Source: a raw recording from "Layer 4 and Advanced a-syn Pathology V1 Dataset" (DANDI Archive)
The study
Alpha-synuclein preformed fibrils (PFFs), which seed Lewy-like aggregates, were injected into mouse primary visual cortex (V1). Neuronal calcium was then imaged in vivo, in layer 4 at 3-6 months after injection and in another mouse line at a later stage of pathology.

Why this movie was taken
It is one of many runs collected to follow V1 activity across months; it was not chosen for its content. It shows live Scnn1a-Cre:GCaMP8s mouse 1999 at 3 months; whether this mouse received fibrils or was a control is not stated. GCaMP8s, targeted mainly to layer 4 excitatory neurons, brightens when they fire; it does not label aggregates. Left: two-photon fluorescence. Right: dF/F of the same field against each pixel's 30th percentile in this clip, 0% (black) to +106% (white); fine speckle is noise and embossed edges are tissue motion. The run is labelled DG, read as drifting gratings; stimulus times are not stored. The clip covers 59.6 s (150 frames, 0.4 s apart, each averaging 4 raw frames at 10 Hz), cut from a 1500-frame run. Frames were rigidly aligned and smoothed. Scale not recorded; orientation may be rotated or mirrored.

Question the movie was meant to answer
Which cells in this field change their calcium signal during the visual stimulation run, when, and how much, if at all?

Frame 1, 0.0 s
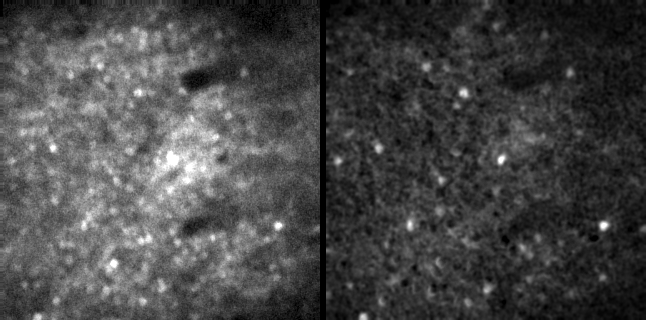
Layer 4 excitatory neurons of mouse primary visual cortex fill this field, small cell bodies packed in a glowing mesh of their own dendrites and axons. In healthy cortex these cells receive thalamic input carrying retinal signals, amplify it through local recurrent connections and pass it mainly to layer 2/3. When a neuron spikes, calcium enters through voltage-gated channels and binds GCaMP8s, which brightens quickly and fades over a few hundred milliseconds or more, so each 0.4 s frame pools spikes rather than resolving them. The elongated dark gaps are probably blood vessels, which contain no indicator and whose haemoglobin absorbs light.

The run asks which neurons respond, presumably to drifting gratings; in other V1 work, a given orientation recruits only a subset. Seeded alpha-synuclein could disturb synapses and excitability, but this animal's treatment is unknown and aggregates are unlabelled.

At this moment activity is sparse. Roughly ten scattered, soma-sized spots stand clearly above their own baseline, strongest in a neuron between the two large gaps and another toward the field's edge, while most cells stay near baseline. Several somata bright in raw fluorescence show little dF/F, so resting brightness, probably expression level or baseline calcium, is no guide to firing. Whether a grating is on is unknown.

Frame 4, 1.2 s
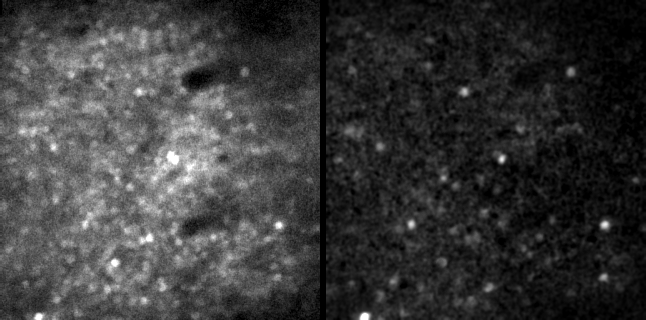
The network is settling out of a weak shared activation while a small set of neurons stays active. The diffuse dF/F of the mesh of dendrites and axons, clearest in the patch between the two large gaps, lingers through 0.8 s and is much fainter by 1.2 s. This probably reflects falling pooled local activity, although a slight focus shift could dim the mesh too.

Most of the bright somata from the start remain bright. Because GCaMP8s fades quickly, their persistence suggests repeated spiking rather than one lingering transient, though a slow baseline change is possible. The neuron between the gaps weakens after 0.4 s, while the one at the field's lower edge strengthens, so the active cells are not rising and falling together. A few others flicker: two adjacent somata near the lower gap brighten modestly by 0.8 s, then fade. No broad recruitment marks a grating onset here.

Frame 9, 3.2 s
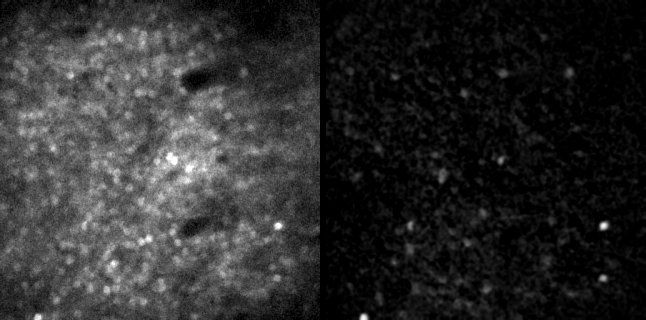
Layer 4 is quietening further, but not as one unit: most of the early active neurons wind down while a few keep firing or join in. The neuron between the two large gaps and several somata toward the opposite side fade over about 2 s. That is slower than a single GCaMP8s transient usually decays, so their firing probably tapers rather than stopping at once. The mesh of dendrites and axons also falls to its lowest level so far at 3.2 s, fitting less pooled activity, although a focus shift could add to this.

Three neurons near the field's edges stay bright. One of them, beyond the lower gap, dips around 1.6-2.0 s and recovers by 2.8 s, which suggests renewed spiking and argues against a uniform loss of signal. Two touching somata away from the gaps brighten together, peaking near 2.8 s, then dim, perhaps through shared input. Such small, staggered changes give no clear sign of grating onset or offset.

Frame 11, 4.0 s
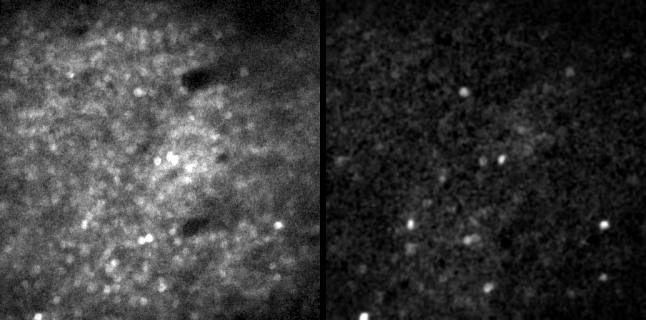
Layer 4 turns from quietening to a renewed, partly shared activation, carried by a small scattered subset. The mesh is still dark at 3.6 s, though a few somata, including one between the two large gaps, are already slightly brighter. By 4.0 s that neuron, a distant one on the far side of the lower gap and one near the upper gap brighten sharply. The adjacent pair beside the lower gap and a few others rise more modestly.

A jump within one or two 0.4 s frames suits GCaMP8s reporting new spiking. The mesh brightens broadly as well, probably from pooled activity in dendrites and axons. A focus shift could contribute, but it would not easily explain such selective somatic rises while the touching pair and one edge neuron barely change.

Common thalamic drive amplified by recurrent connections is a likely source. This could be a grating onset recruiting cells tuned to it, but spontaneous or arousal-linked activity fits equally well.

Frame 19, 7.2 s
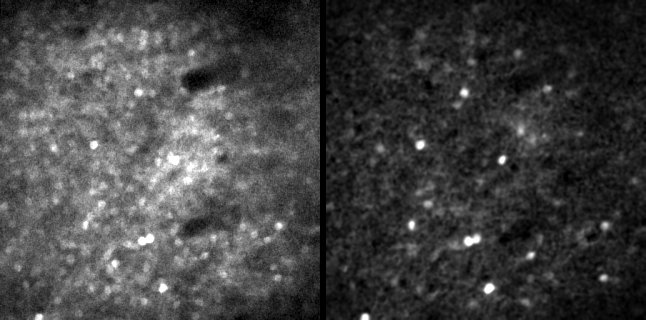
Layer 4 goes through a second wave of recruitment on top of a core of neurons that never stops. The mesh of dendrites and axons peaks near 4.4 s and is dark by 5.2-6.0 s. Meanwhile the neuron between the gaps, the one near the upper gap and a third across the field stay bright. Holding for about 3 s, longer than a GCaMP8s transient, suggests continued spiking, perhaps sustained by recurrent excitation or a preferred stimulus.

The adjacent pair beside the lower gap joins sharply at 4.4 s, sags by about a quarter as the mesh darkens, and returns to full signal at 6.4 s. Another neuron, below the lower gap, is already strong at 4.4 s and climbs to the top of the scale by 6.0 s, while one near the edge fades. A neuron only modestly active at 6.0 s becomes one of the brightest by 7.2 s, clear in raw fluorescence too.

Between 6.0 and 6.4 s the pair, this neuron and at least two others step up in the same frame as the mesh. That shared step suggests common drive, which a grating or an arousal change could supply, although embossed texture shows some tissue movement. The different later courses show that each cell also has its own drive.

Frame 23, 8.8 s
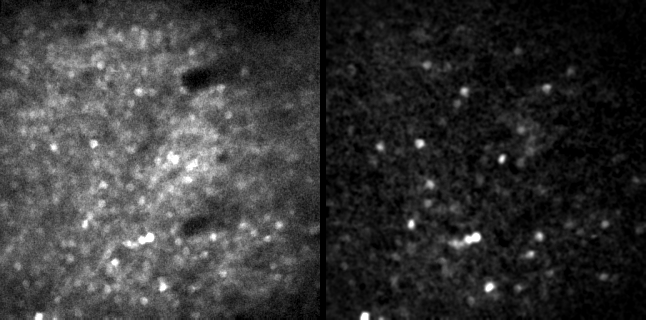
Layer 4 loses its diffuse shared signal while firing stays concentrated in a small, slowly changing set of neurons. The mesh patch between the gaps is brightest around 7.6-8.0 s and much fainter by 8.8 s, as is the mesh elsewhere, probably because pooled activity in dendrites and axons falls.

Most strongly active neurons, including the one between the gaps, outlast this decline, which suggests continued spiking. Turnover continues around them: a neuron toward the field's edge brightens by 7.6 s and another nearer the centre emerges from 8.0 s, while one near the opposite edge fades. By 8.8 s a neuron just beyond the lower gap is also clearly brighter. Such rises against a darkening mesh are hard to explain by one focus shift.

In the adjacent pair, the partner nearer the gap strengthens, and a soma or process on the pair's other side brightens by 8.8 s. Shared input or local coupling could link them, but overlapping fluorescence may contribute. No field-wide step marks a grating onset.

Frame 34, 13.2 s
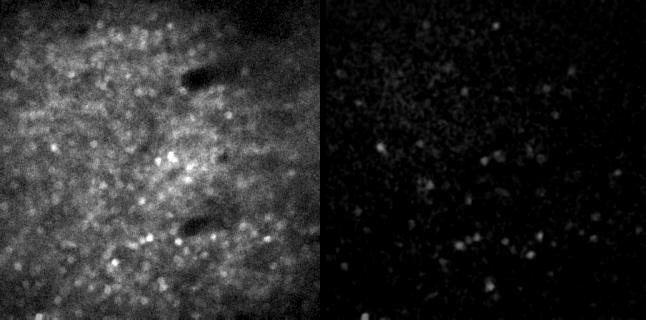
Layer 4 swaps part of its active ensemble, then falls to its quietest state so far. From 8.8 to 10.4 s the earlier group winds down: the adjacent pair beside the lower gap dims and the neuron between the gaps loses about half of its signal, fitting reduced spiking and calcium clearance. From 10.8 to 11.6 s a close neighbour of that neuron, a previously silent soma at the lower gap's margin and another near the edge brighten together, while the neuron just beyond the lower gap recovers strongly.

The mesh rises with them, so shared drive is plausible, but embossed texture makes its share of activity uncertain; the cell-specific exchange is firmer. A changed stimulus could drive it, as could spontaneous activity. The structure beside the pair now looks like a separate soma, outlasting its neighbours' decline, so overlap alone does not explain it.

By 13.2 s mesh and nearly all active somata dim together. The outlines of quiet cells stay sharp through this dip and lose less than the mesh, which argues against a focus shift; falling shared drive is the likelier reason.

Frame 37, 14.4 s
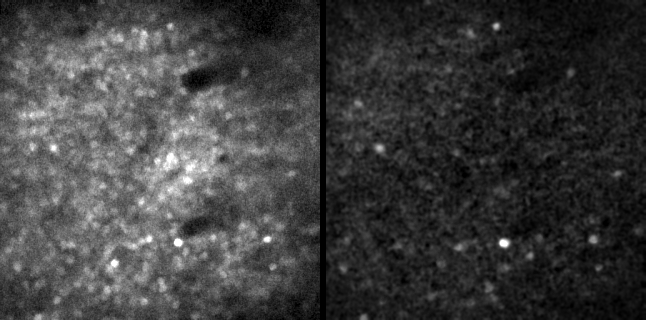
Layer 4 reaches a trough at 13.6 s, then reactivates with one neuron far ahead of the rest. The soma at the lower gap's margin that flared near 11.6 s has fallen to a faint signal at 13.2-13.6 s, then rises at 14.0 s and by 14.4 s is the brightest cell in the field, at the top of the dF/F scale and clear in raw fluorescence too. This two-frame climb suggests a burst of spikes, too local for a focus shift to explain easily. A soma farther along the same side and one beyond the upper gap brighten more modestly by 14.4 s.

The mesh lifts across most of the field, by about twice as much as the contrast of quiet cell bodies. That pattern fits added diffuse signal, probably pooled activity in dendrites and axons, better than a change of overall brightness. Against that rise, the small somata between the gaps and the adjacent pair beside the lower gap stay flat or fade, so recruitment is selective. A preferred grating or spontaneous recurrent drive could produce this; the response alone cannot distinguish them.

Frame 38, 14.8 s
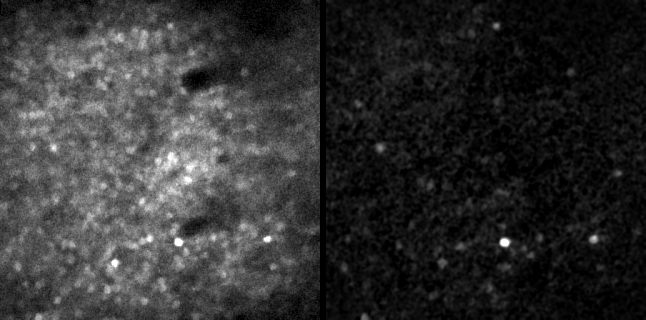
Layer 4's diffuse activation collapses within one frame, while two neurons on the lower-gap side keep signalling strongly. The soma beside that gap stays at the top of the dF/F scale, so calcium remains high, though clipping hides whether it is still rising. The soma farther along the same side brightens further as the surrounding mesh darkens, which suggests added spiking in that cell and is hard to explain by a general loss of focus.

Elsewhere, the neuron toward the opposite edge, its fainter neighbour and the soma beyond the upper gap all dim but remain visible, as expected if their firing eases and GCaMP8s begins to decay.

The quiet cell bodies stay as sharp as before and lose only about half as much as the mesh. A brightness change would have dimmed both alike and a focus shift would have blurred the cells, so a short shared volley in dendrites and axons is the better account of the lift at 14.4 s. The strong somatic response is nevertheless confined to a few cells, with no field-wide recruitment.

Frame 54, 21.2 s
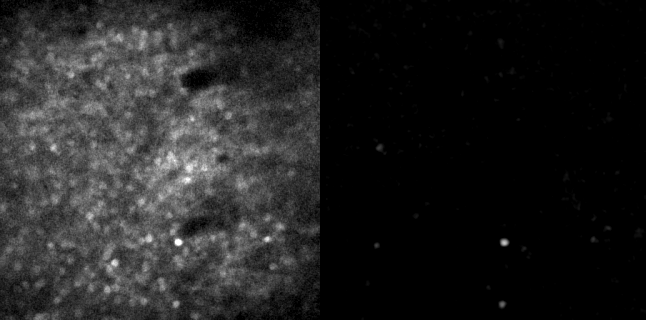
Layer 4 keeps one neuron strongly active for more than 6 s while a few others take turns around it. The soma beside the lower gap sits at the top of the scale from 14.8 to 16.0 s and from 17.6 to 20.4 s, dipping only near 17 s. This far outlasts a single GCaMP8s transient, so it suggests repeated spiking, though impaired calcium clearance can't be excluded.

The soma farther along the same side holds near half scale until 20 s, then falls, while one near the field's lower edge, not visible at 16.8 s, is strong from 17.6 to 20.0 s. A neuron at another edge brightens around 17.6-18.0 s and weakens slowly. By 19.2-20.0 s two small touching somata just beyond the long-active cell brighten moderately; the earlier adjacent pair stays nearly silent. These separate timings suggest cell-specific drive, not one common onset.

At 16.8 and 21.2 s mesh and somata dim together. Quiet cell bodies stay sharp and lose only about 60% as much as the mesh, so a fall in diffuse dendritic and axonal signal fits better than defocus or a brightness change, and the still-bright somata rule out network silence.

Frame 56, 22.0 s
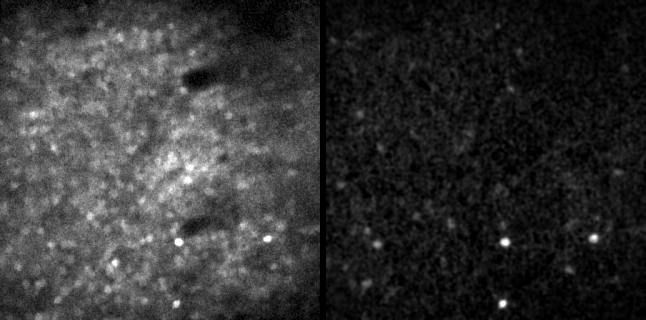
Layer 4 regains its lost diffuse signal and, on top of that, one neuron fires again sharply. The soma farther along the lower-gap side, moderately active until 20 s, is barely above baseline at 21.2 s and modest at 21.6 s, then nears the top of the dF/F scale at 22.0 s and clearly brightens in raw fluorescence. A rise this steep within one frame, far above the mesh's, suggests a fresh burst of spikes in a cell already seen active, not recruitment of a new one.

The neuron near the lower edge strengthens already by 21.6 s, and the long-active one beside the gap brightens again by 22.0 s, so both probably kept firing through the dip. A few other somata rise weakly, one toward the field's side edge more clearly, while one in the middle of the far side does not.

The mesh lifts almost evenly, by about 20%, but the contrast of quiet cell bodies gains only about half of that. A brightness recovery would have raised both equally, so pooled dendritic and axonal activity is probably returning, and it may inflate the somatic gains. A grating change could have driven the burst, but nothing here shows it.

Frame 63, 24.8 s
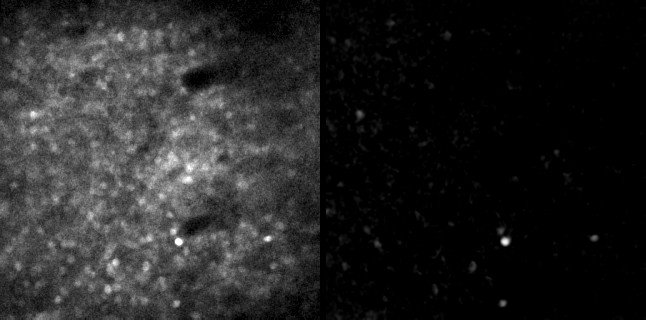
Layer 4's latest ensemble winds down at different rates, leaving the long-active neuron beside the lower gap almost alone. The neuron farther along that side, which fired sharply at 22.0 s, dims unevenly, still above half scale at 24.4 s and fainter at 24.8 s. Its decline lasts longer than a single GCaMP8s transient, which suggests an initial burst followed by tapering spikes. The lower-edge neuron instead stays strong through 23.2 s and is clearly weaker by 24.4 s, while a soma on the far side of the long-active cell brightens around 22.4-23.2 s and then fades.

Others join: a neuron toward the field's side edge rises by 24.0 s, visibly in raw fluorescence too, and a small soma touching the long-active cell is faintly active from 22.4 s and stands out by 24.4 s. Shared input could link these neighbours, though spillover of light may contribute.

The long-active cell has stayed high for most of 10 s, probably through repeated spiking. At 24.8 s the mesh dims more than the quiet cell bodies do, with no blurring, so diffuse activity is probably falling, and its loss may exaggerate the final somatic decline.

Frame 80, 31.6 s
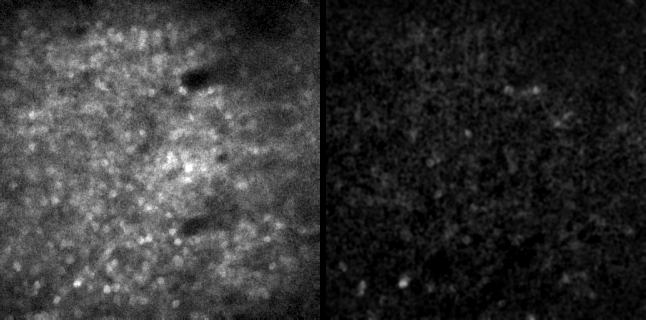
Layer 4 hands its strongest activity from the long-active neuron beside the lower gap to two neighbours near the field's lower corner. The long-active cell, high for most of the time since 14.4 s, dims from 24.8 s, partly recovers with the mesh at 27.2-28.0 s, is faint by 29.2 s and near baseline by 30.4 s. It stays at baseline when the mesh lifts again at 31.6 s, so a field-wide change cannot explain the loss. Its return to baseline argues against lasting calcium overload; the slow decline probably reflects tapering spikes, though slow clearance remains possible. The lower-edge neuron fades in parallel.

One corner neuron appears by 27.2 s and is strong at 27.6-28.4 s. The other starts near 28.0 s; both peak together at 29.6 s, and the second stays the brighter as the first fades. At 30.4 s it is the brightest cell although the mesh is dark, which supports cell-specific spiking. A brief group of somata around the lower gap at 28.0 s mostly fades.

By 31.6 s two somata below the upper gap brighten, also in raw fluorescence, but the general mesh lift may inflate this. This staggered turnover shows no clear grating onset.

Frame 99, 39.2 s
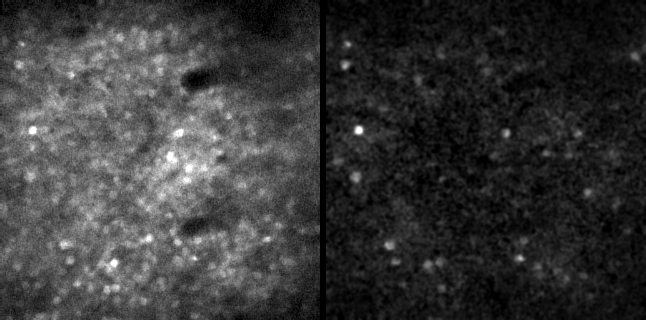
Layer 4 again replaces its active set, moving from the neuron near the lower corner to a scattered group that includes several somata along the same side edge. The corner neuron, strongest near 32.8-33.2 s, stays bright at 34.0 s when mesh and most somata darken together. Quiet cell bodies keep their sharpness in that dip and lose less than the mesh, so diffuse activity probably falls while this cell goes on firing. It then weakens by 36.8 s and is barely distinct at 39.2 s, probably as its spiking tapers. A neuron toward the upper gap fires in a single brief flash at 32.8 s.

By 36.8 s, one neuron farther up that edge and another below the lower gap switch on. The second has largely faded by 38.0 s, while a third, at the side edge, appears by 37.2 s and stays the brightest cell at 39.2 s, clear in raw fluorescence too. At 38.0 s tissue movement smears the cells, but its sharp, round signal afterward supports genuine spiking. Other somata, including one between the gaps, are moderately active. Shared visual or arousal-linked drive could contribute, but the staggered recruitment does not identify a grating onset.

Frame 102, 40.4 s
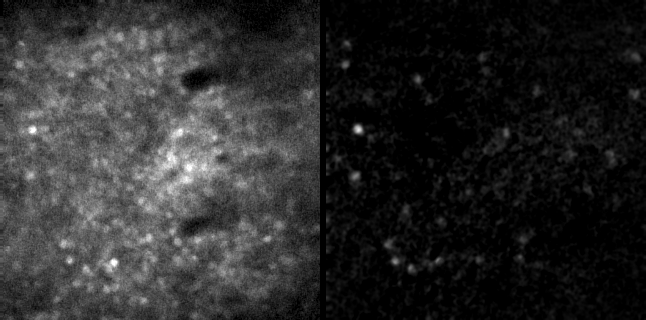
Layer 4 winds down most of its scattered group, while two side-edge neurons hold their signal longest. The brighter one stays at the top of the scale through 39.6 s, then dims stepwise but still leads at 40.4 s, as expected if its firing tapers and calcium clears. Its neighbour along the edge instead strengthens at 39.6 s and weakens from 40.0 s, so the two are not simply following one shared signal.

The neuron between the gaps loses nearly half of its signal at 39.6 s, while the mesh is unchanged. Quiet cells across the field lose contrast in that same frame, however, so tissue movement may account for part of this loss. A small soma near the lower corner brightens while its partner holds, then both fade. A faint structure beside the leading neuron appears at 39.6-40.0 s and fades; it could be a dendrite or another cell, or partly movement.

From 40.0 s the mesh and many somata dim together and cell outlines are visibly softened. Falling pooled activity and movement or a focus shift therefore act together here and cannot be separated. A few weak somata emerge at 40.4 s, but no broad recruitment marks a grating onset.

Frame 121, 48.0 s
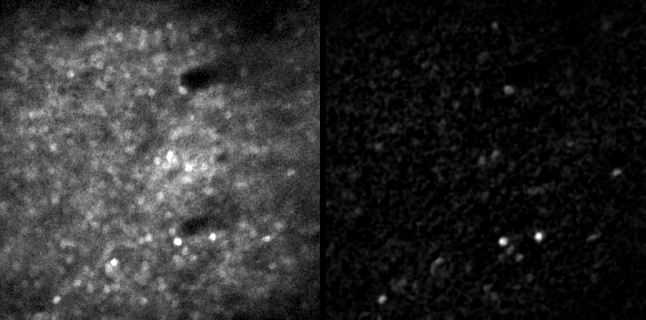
Layer 4 passes its strongest activity through three small sets of neurons around the lower gap and lower corner, ending with two cells at that gap's margin. At 40.8-41.2 s one member of the early adjacent pair fires strongly without its partner, together with two neurons near the corner. It and one corner cell brighten further as the mesh darkens, which points to cell-specific spiking. The leading side-edge neuron has faded strongly by 41.6 s.

By 42.0 s a neuron below the gap is among the brightest cells and soon leads. The mesh lifts at that moment only on its side of the field, so local dendrites and axons probably join in. The neuron weakens over several seconds, longer than a single GCaMP8s transient, probably as repeated spiking tapers.

The final two are cells seen before: the long-active neuron beside the gap, silent since about 30 s, and the one just beyond the gap. They switch on together at 46.4 s, near the top of the scale at 46.8 s, and stay bright at 48.0 s as the mesh dims, which supports continued firing. Shared input could couple them, but their neighbour below the gap is fading. A corner neuron bright at 46.8 s weakens too, while a soma beside the upper gap emerges. This local relay shows no field-wide grating onset.

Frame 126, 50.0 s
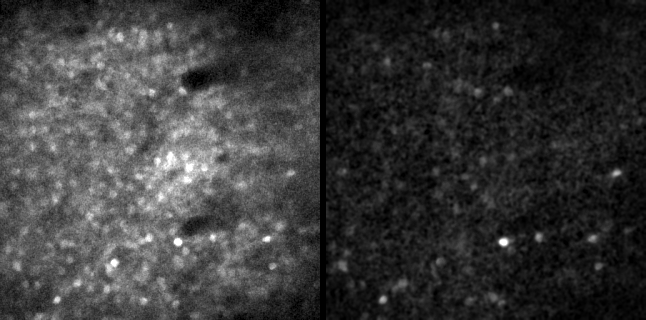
Layer 4 begins to split the pair of neurons at the lower gap's margin: one keeps firing strongly while its partner winds down. Both dim a little through 48.8 s as the mesh darkens. One then climbs back to the top of the dF/F scale by 49.2-50.0 s, also very bright in raw fluorescence, which suggests renewed spiking. The partner rebounds only briefly near 49.6 s and is down to about half scale at 50.0 s, when the mesh is at its highest, so its loss probably reflects tapering spikes rather than focus. Their near-joint rise earlier therefore need not mean tight coupling; any shared input did not hold them together.

Toward the side edge, a neuron weakly active at 48.8 s brightens by 49.2 s and stays visible, clear in raw fluorescence too, while another farther up that edge strengthens by 49.6-50.0 s. Both outpace the mesh, favouring spiking. The weaker somatic rises elsewhere accompany an almost even mesh lift, probably partly pooled activity, though quiet cell bodies gain nearly as much, so a brightness change cannot be excluded. Neither identifies a grating onset.

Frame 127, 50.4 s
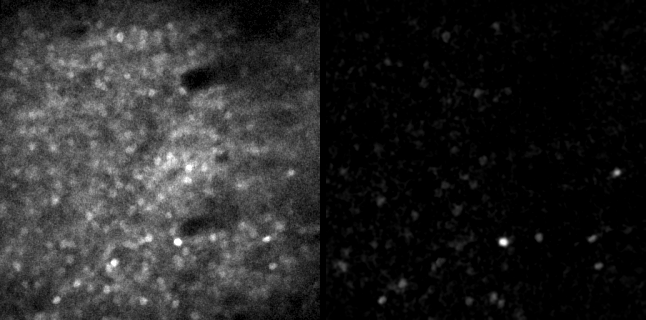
Layer 4 loses its diffuse signal within a single 0.4 s frame, while the neurons that were already active largely hold on. The neuron at the lower gap's margin stays at or near the top of the dF/F scale, so its calcium remains high, probably through continued spiking, though one frame of slow decay would look similar. The side-edge neuron also stays clearly bright, and two small somata toward the lower edge keep their modest signal as the mesh around them darkens.

The margin neuron's former partner and the somata below the upper gap dim along with the mesh, so their loss cannot be assigned to reduced firing. The raw fluorescence falls too, and one active soma toward the side edge becomes more elongated, which hints at slight tissue movement. Quiet cell bodies, however, stay as sharp as before and lose only about half as much as the mesh. Neither defocus nor a brightness change predicts that, so much of the drop is probably a fall in pooled dendritic and axonal activity. A drop shared by the mesh alone remains weak evidence for a grating offset, because such dips recur throughout the run.

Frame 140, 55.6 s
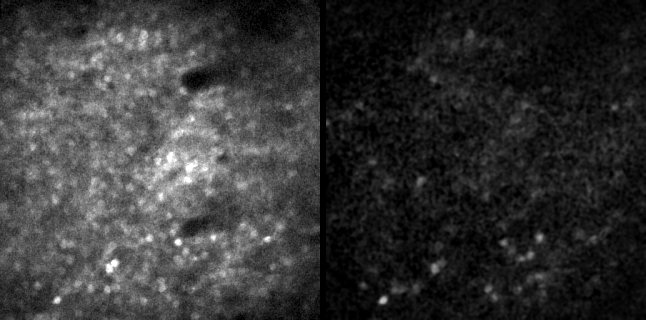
Layer 4 loses its leading neuron and, after a quiet trough, lights up several small somata nearby. The neuron at the lower gap's margin stays near the top of the dF/F scale through 52.4 s, then drops over about a second and lingers at a little under half scale to 55.6 s. It does not share in the mesh lift that ends the interval, so its decline probably reflects tapering spikes and slow calcium clearance, not focus. The side-edge neuron winds down sooner and is nearly lost by 53.2 s.

At 54.0 s mesh and most somata are dark together. Cell outlines are as sharp as at any time, so diffuse activity has probably fallen rather than the plane shifted. By 55.6 s a corner neuron, active until 52.8 s, rebounds to become the brightest cell, while two touching somata nearby and a few below the gap brighten, some clearly in raw fluorescence. They exceed the lifted mesh, favouring renewed spiking, though that lift may inflate them. Shared drive to this patch is possible, but no grating onset is identifiable.

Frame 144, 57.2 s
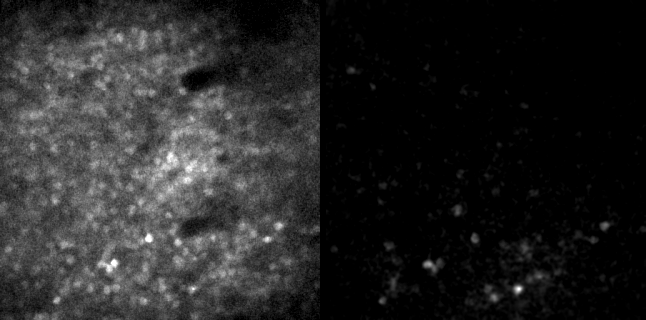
Layer 4 replaces the small group that had just lit up, and the new cells keep their signal through another field-wide dip. The corner neuron and the somata below the lower gap fade from 56.0 s and do not regain their level when the mesh lifts at 56.8 s, so their brief activity probably ended as spiking stopped and calcium cleared.

By 56.8 s a neuron near the lower edge brightens, then leads the field at 57.2 s. A third soma emerges against the touching pair near the corner and outshines both as they dim. Shared input could link this trio, but overlapping fluorescence or a small shift may contribute. Two somata on the corner side of the gap and one near the opposite side edge also join.

At 57.2 s mesh and raw fluorescence drop together, yet the leading neuron strengthens, favouring real spiking. The drop is uneven: a mesh patch survives below the gap, about 10% brighter relative to its norm than the rest. Quiet cell bodies also lose only about half as much as the mesh. Both argue against a simple brightness change and suggest that diffuse activity fell elsewhere while local dendrites and axons stayed active around the leading neuron, though an uneven tissue shift could contribute. No grating onset is identifiable.

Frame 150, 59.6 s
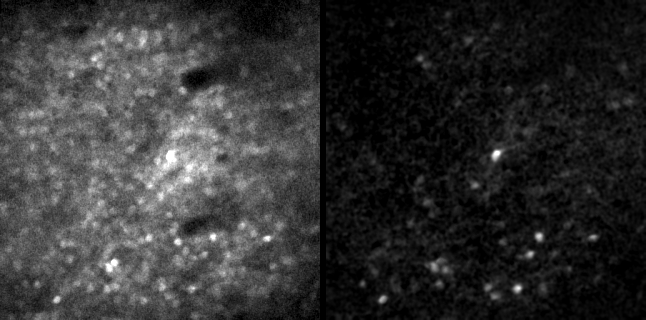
Layer 4 ends the clip by recruiting a new scattered set of neurons out of a field-wide trough, led by one between the two large gaps. Mesh and most somata darken together to 58.4 s, but cell outlines stay sharp and lose less than the mesh, so falling diffuse activity is likelier than defocus. The lower-edge neuron stays bright through both dip and recovery, about 3 s in all, which suggests repeated spiking.

The neuron between the gaps, immediately beside the one that led the first seconds, is barely visible at 58.8 s, clear at 59.2 s and the brightest cell at 59.6 s, still climbing after the mesh has levelled off. That favours a burst of spikes over a focus gain. A faint extension beside it may be a calcium-filled dendrite or a slight shift. Two somata just beyond the lower gap, both active earlier, switch on by 59.2 s and hold, so common drive is possible.

Over this minute, small ensembles replaced one another without an identifiable grating onset. Without stimulus times or treatment, neither tuning nor an alpha-synuclein effect can be inferred.

